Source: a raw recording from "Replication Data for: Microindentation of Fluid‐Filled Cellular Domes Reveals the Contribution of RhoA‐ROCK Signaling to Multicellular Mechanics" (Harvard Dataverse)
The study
The authors indent fluid-filled domes, places where a cultured cell monolayer lifts off the dish, with a micro-tensiometer to test what RhoA-ROCK signalling does in multicellular mechanics. The deposit does not state cell type or species; a lab sheet suggests iPSC-derived choroid-plexus-like epithelium (inferred).

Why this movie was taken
It belongs to a permeability assay with 4 kDa dextran, in which nine fields were each recorded twice at '0hr' and twice at '2hr' of Rho activation, with no untreated time-matched control. This is field 3, second '0hr' run, begun 12 min after the first. It is taken as baseline, but whether activator had just been added is not recorded. Live monolayer, top view. Grey is 488 nm-excited fluorescence, inferred to be the dextran; darker areas then have less dye in the optical section. There is no recorded cell label, domes are not annotated, and the bright specks are unidentified. One confocal plane, 4x/0.2 NA, 3.04 µm/pixel, field 3.1 mm wide; 4 frames, 78 s apart, 0 to 234 s. Times of dextran and drug addition are not recorded; no stimulus is recorded during the movie. Contrast is fixed within the movie, with the brightest specks clipped; brightness cannot be compared between movies.

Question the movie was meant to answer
How is the dextran signal distributed across this field at '0hr', and does it change over about 4 min?

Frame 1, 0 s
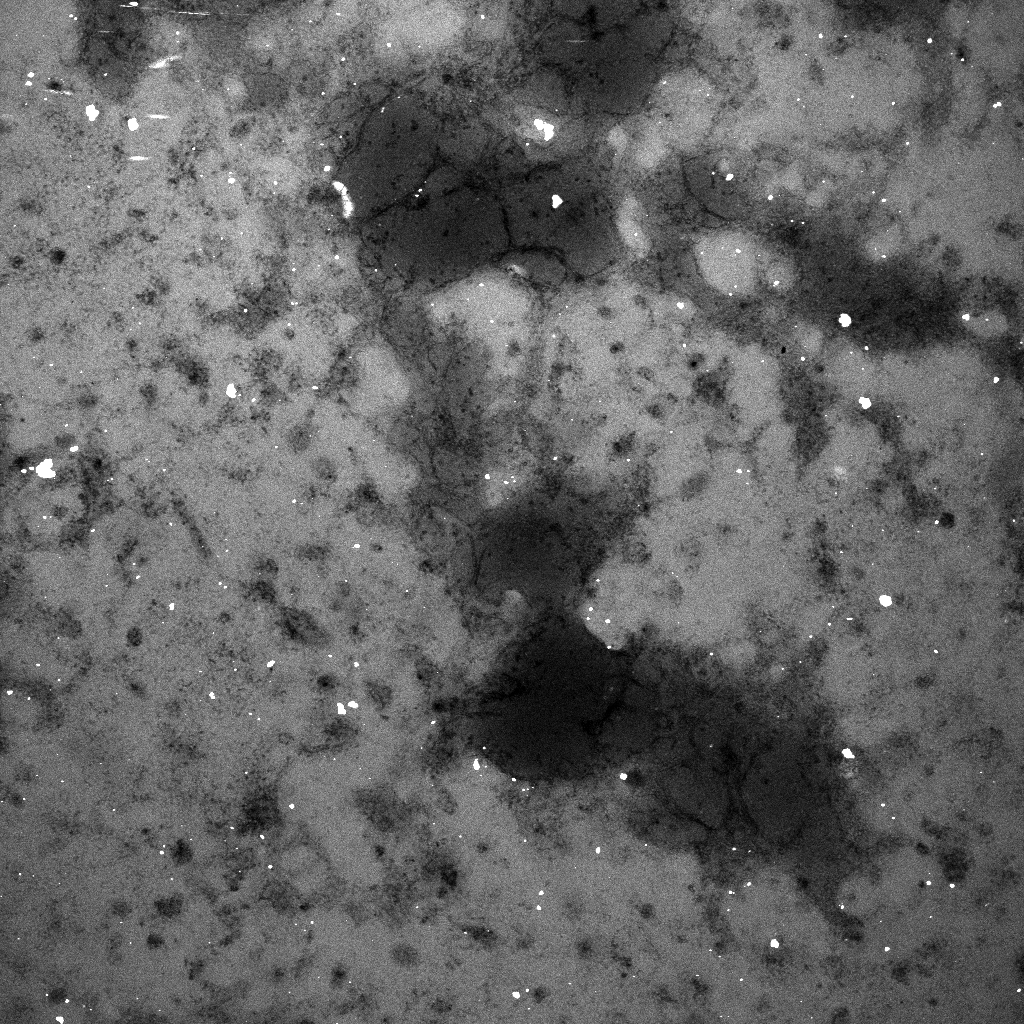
A cultured epithelial monolayer, possibly choroid-plexus-like, separates the medium above from a thin space beneath. In epithelia generally, tight junctions restrict passage between cells while ion transport draws water across; where fluid collects under the sheet, it lifts into a dome, with actomyosin tension and adhesion resisting the pressure. RhoA-ROCK signalling sets much of that tension and can also loosen junctions, so the assay asks whether 4 kDa dextran, small enough to slip through weakened junctions, crosses more easily after Rho activation. This run serves as the baseline, though activator may already be present.

The dextran, if that is the signal, is already unevenly distributed. Most of the field holds a moderate level, while smooth-floored territories several hundred micrometres across hold much less. These could be raised domes whose sealed lumens exclude dye, or thick tissue displacing it from the section; the thin, darker lines crossing them are perhaps folds or cell-dense ridges. Smaller dark mottles probably mark cells or clumps intruding into the dyed fluid. Rounded bright pockets, some beside the dark territories, may be deeper pools or dye-filled blisters. A single plane cannot show which side of the sheet the dye occupies, so one frame cannot establish barrier tightness.

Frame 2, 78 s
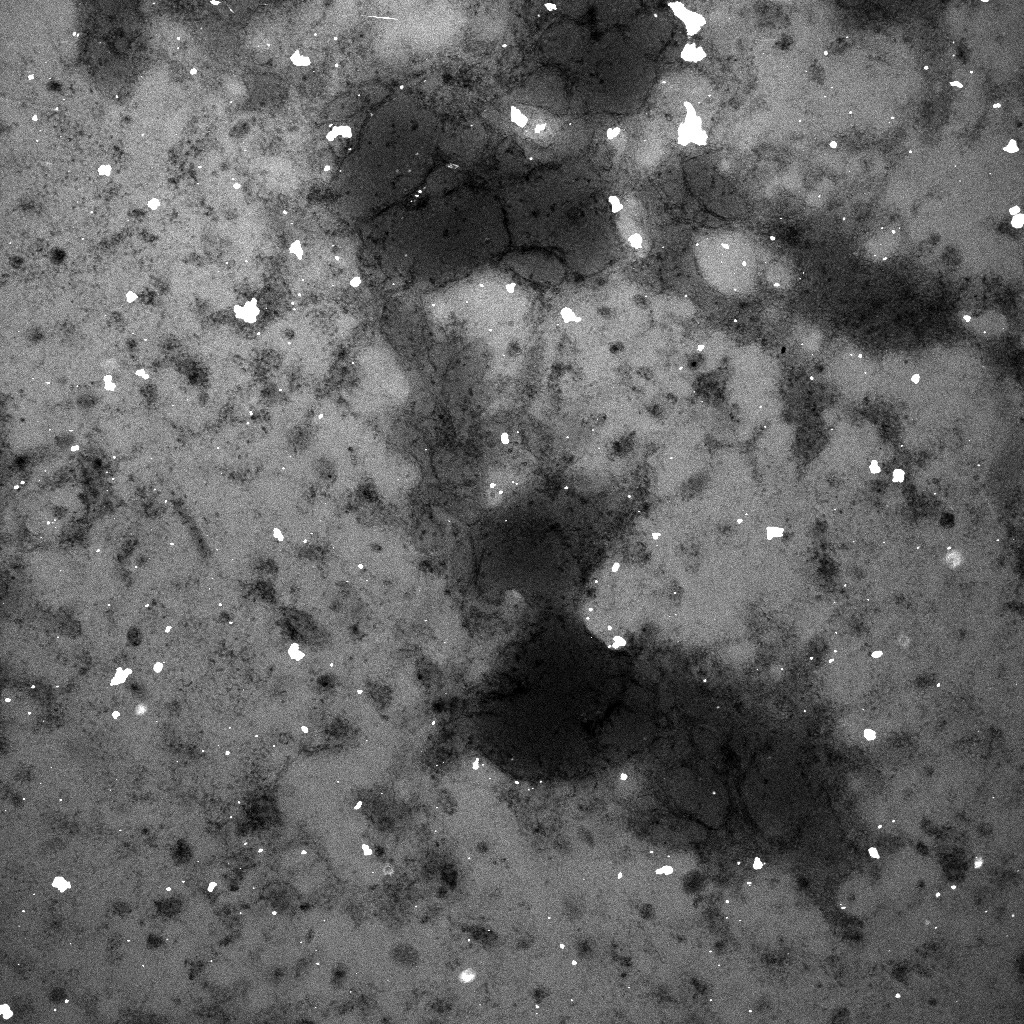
The monolayer holds its dye pattern over this interval: the low-dextran territories, the dark lines crossing them and the brighter pockets beside them keep their outlines, with no clear filling or emptying. That stability is informative. A free 4 kDa dextran should diffuse roughly 200 µm in 78 s (from the coefficient in PMC3821608), so the crispest borders, about 15 µm wide, would soften within seconds if dyed and undyed fluid were in open contact. Cells probably maintain them, either as a barrier around poorly dyed fluid or by occupying space in the thick optical section. Neither option distinguishes a tight barrier from slow leakage.

The fluid carries far more loose material than before: clumps over about 20 µm across rise from about 26 to 62, and most are in new places, so debris or dye aggregates are probably settling or drifting into the plane. One has arrived at the tip of a dyed bay beside the darkest territory. A dye-excluding body about 70 µm wide has left that territory's edge and a similar one has appeared elsewhere, perhaps floating cell clusters. A few tiny specks along a fold stay put, as if attached to the cells. No coordinated contraction or dome collapse is visible.

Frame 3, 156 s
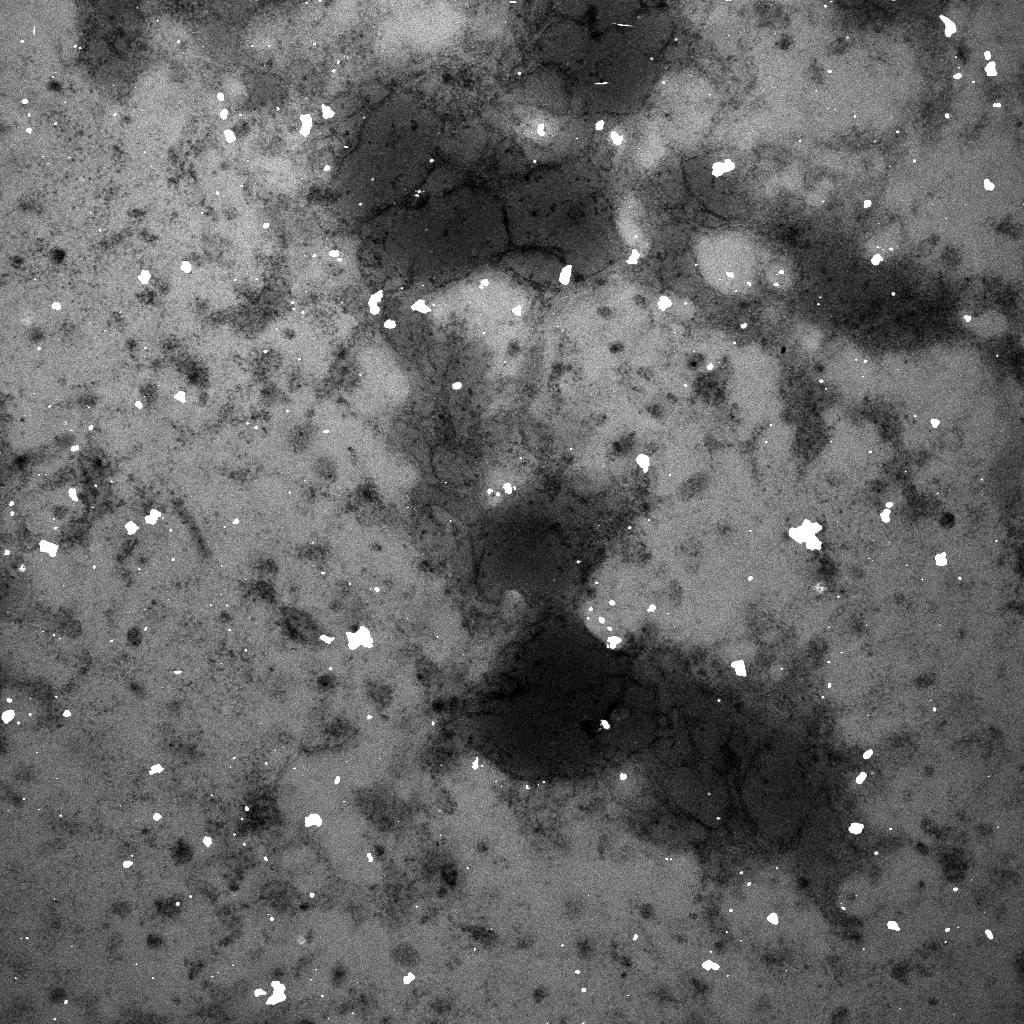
The monolayer still holds its dye pattern after two intervals: the low-dextran territories, their dark dividing lines and the bright pockets match the previous frame, with no visible filling, draining or dome movement. Whatever keeps dextran low there, whether a sealed lumen or displaced fluid, is stable on this timescale, though slow leakage would still go unseen.

The particles give a hint about geometry. Most large clumps have been replaced and their number has grown again, from about 62 to 74, as expected if suspended debris is settling. Short streaks over one low-dextran territory suggest particles moving during the scan, so mobile fluid probably lies above at least part of it; stage stepping may help drive that flow. By contrast, the clump in the dyed bay beside the darkest territory has shifted only about 12 µm since the last frame, settling into the tip. In the rounded pocket, two specks, if correctly matched, have moved about 60 to 90 µm toward one side, while one in its smaller neighbour has not moved. These pockets may be hollows open to the dyed medium, where particles settle and are sheltered from flow. That would favour dye mainly above the sheet and weaken the dye-filled blister idea, but without a depth series, particles lying over closed pockets would look similar.

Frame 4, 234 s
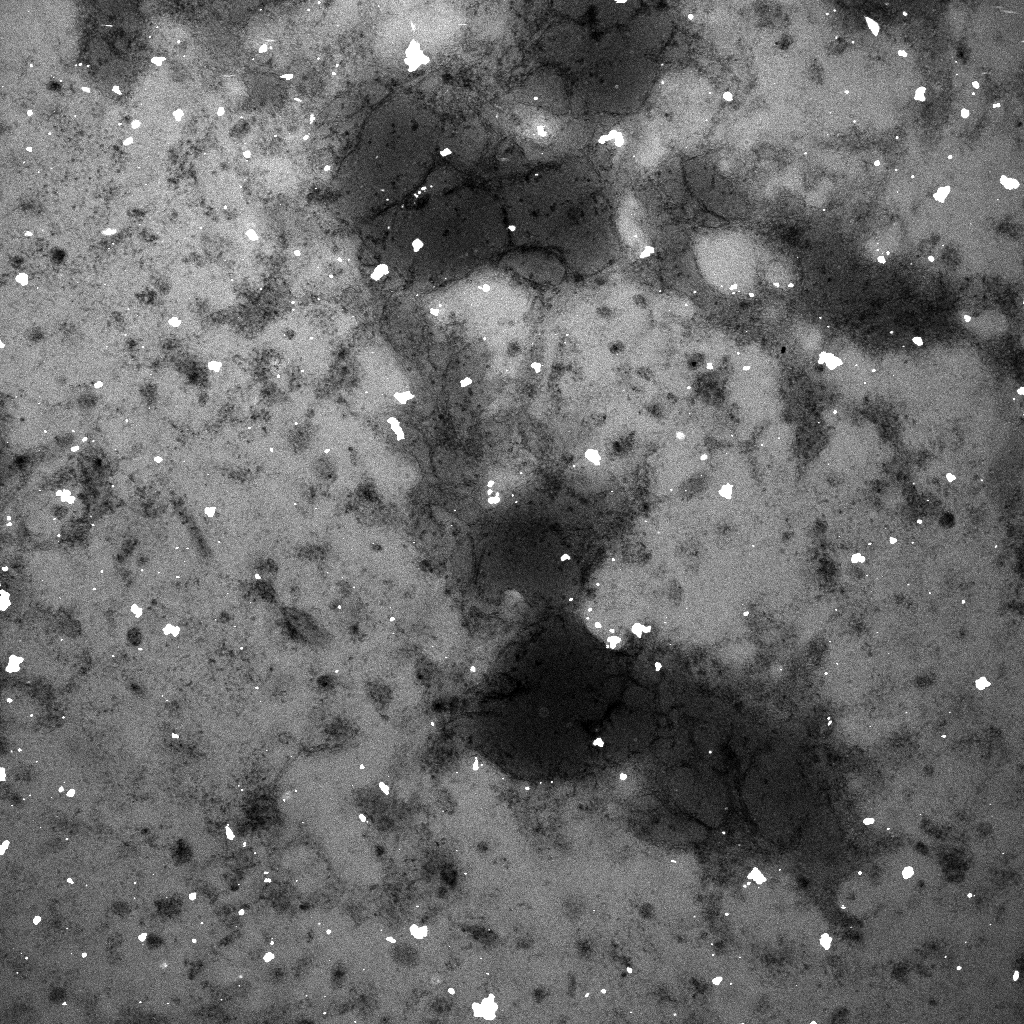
The epithelium ends the run with its dextran pattern intact: over nearly 4 min the low-dextran territories neither fill nor spread, and their dividing lines and neighbouring bright pockets keep their shapes. The whole field is about 4% brighter than at the start, but territories and surroundings brighten nearly alike, leaving room for at most about 2% of the missing dye to have entered. No dome visibly collapses and no sudden breach appears. Slower paracellular leakage remains untested, as does any difference between untreated and newly activated tissue.

The particles modestly strengthen the case for a physical wall at some of these borders. In the rounded pocket, specks have moved another 35 to 40 µm toward the same side and now lie at the rim, one just beyond the brightest floor. In its smaller neighbour, one speck seems to have joined another that has sat there since the start. In the bay beside the darkest territory, the large clump that arrived at 78 s has stayed at the tip, one small speck has edged about 20 µm toward the curved border, and a new clump rests beside the bay. Settling or gentle flow probably carries particles until the tissue stops them, as expected if raised domes enclose dyed hollows. Other clumps now lie over the low-dextran territories, again suggesting mobile fluid above. The specks' depth is unknown, so dye-filled blisters remain possible but less likely.

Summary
A cultured epithelium separates the medium from fluid beneath it. In epithelia generally, tight junctions limit leakage between cells, ion transport draws fluid under the sheet to raise domes, and actomyosin tension, partly set by RhoA-ROCK, resists that pressure. At 0 s, dextran, if that is the signal, was already uneven: low-dextran territories hundreds of micrometres wide, crossed by darker lines, lay beside brighter pockets. This arrangement persisted at 78, 156 and 234 s, with no visible filling, draining, contraction or dome collapse. Free dextran would blur the crispest edges, about 15 µm wide, within seconds, so the tissue probably maintains them, either by enclosing poorly dyed fluid or by displacing dye from the thick optical section. What did change was the loose material: clumps over about 20 µm across rose from about 26 to 87, and most changed position between frames, indicating mobile fluid from which debris was probably settling. A large clump lodged at the tip of a dyed bay by 78 s and stayed. By 234 s, specks lay along the rims of a rounded pocket and its smaller neighbour, as if stopped by walls. This favours raised domes surrounding dyed hollows, but one plane cannot confirm which side of the sheet the dye occupies.

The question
The movie answers this partly. At this '0hr' time point, dextran is patchy: a moderate level over most of the field, large low-dextran territories, small dark mottles, and pockets brighter than their surroundings. All four frames show this, and the pattern does not change over about 4 min. The whole field dims about 2% at 78 s and is about 4% brighter by 234 s, but territories and surroundings change nearly together and another field of the same run brightens similarly, so this is probably not leakage into domes. Any filling was at most about 2% of the missing dye. For comparison, dextran injected into MDCK domes stayed inside for 5 min (PMC6934680). The frames do not show how tight the barrier is. Slower leakage could escape notice, dye may have been added long before, and low signal could mean exclusion or tissue thickness. Without a recorded activator time or an untreated control, nothing can be attributed to Rho.

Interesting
First, low-dextran territories differ in level: the lower central one is darkest, at about 0.23 of its surroundings, while upper ones are near 0.4. Neighbouring domes might differ in height or past leakage. The difference is clear, the cause uncertain. Depth stacks and dye recovery after bleaching inside each territory would separate these.

Second, dark lines divide the territories and hold their shape in all frames. They could be folds or cell-dense ridges anchoring the sheet between neighbouring domes. I am fairly confident they are tissue structures, but not that they bear load. Actin and phospho-myosin staining, or laser cutting of a line, would test this.

Third, about 16 specks stay in place in all four frames, several at territory borders, and two more on a line in the upper territory hold within a few micrometres as others gather beside them, while most clumps move. Retention is likely; whether they are stuck to cells, caught in creases or taken up by dying cells is a guess. Washing, a viability stain and high-magnification stacks would help.

Fourth, the fluid may have been disturbed shortly before this run. In another field, large clumps were few and steady throughout the first '0hr' run (about 13), then jumped to 62 when the second began and rose to about 100, with new motion streaks. Mixing, or an addition of dye or activator, could do this. The jump is clear, its cause a guess, and it makes calling this run untreated baseline less safe. A log of additions would settle it.

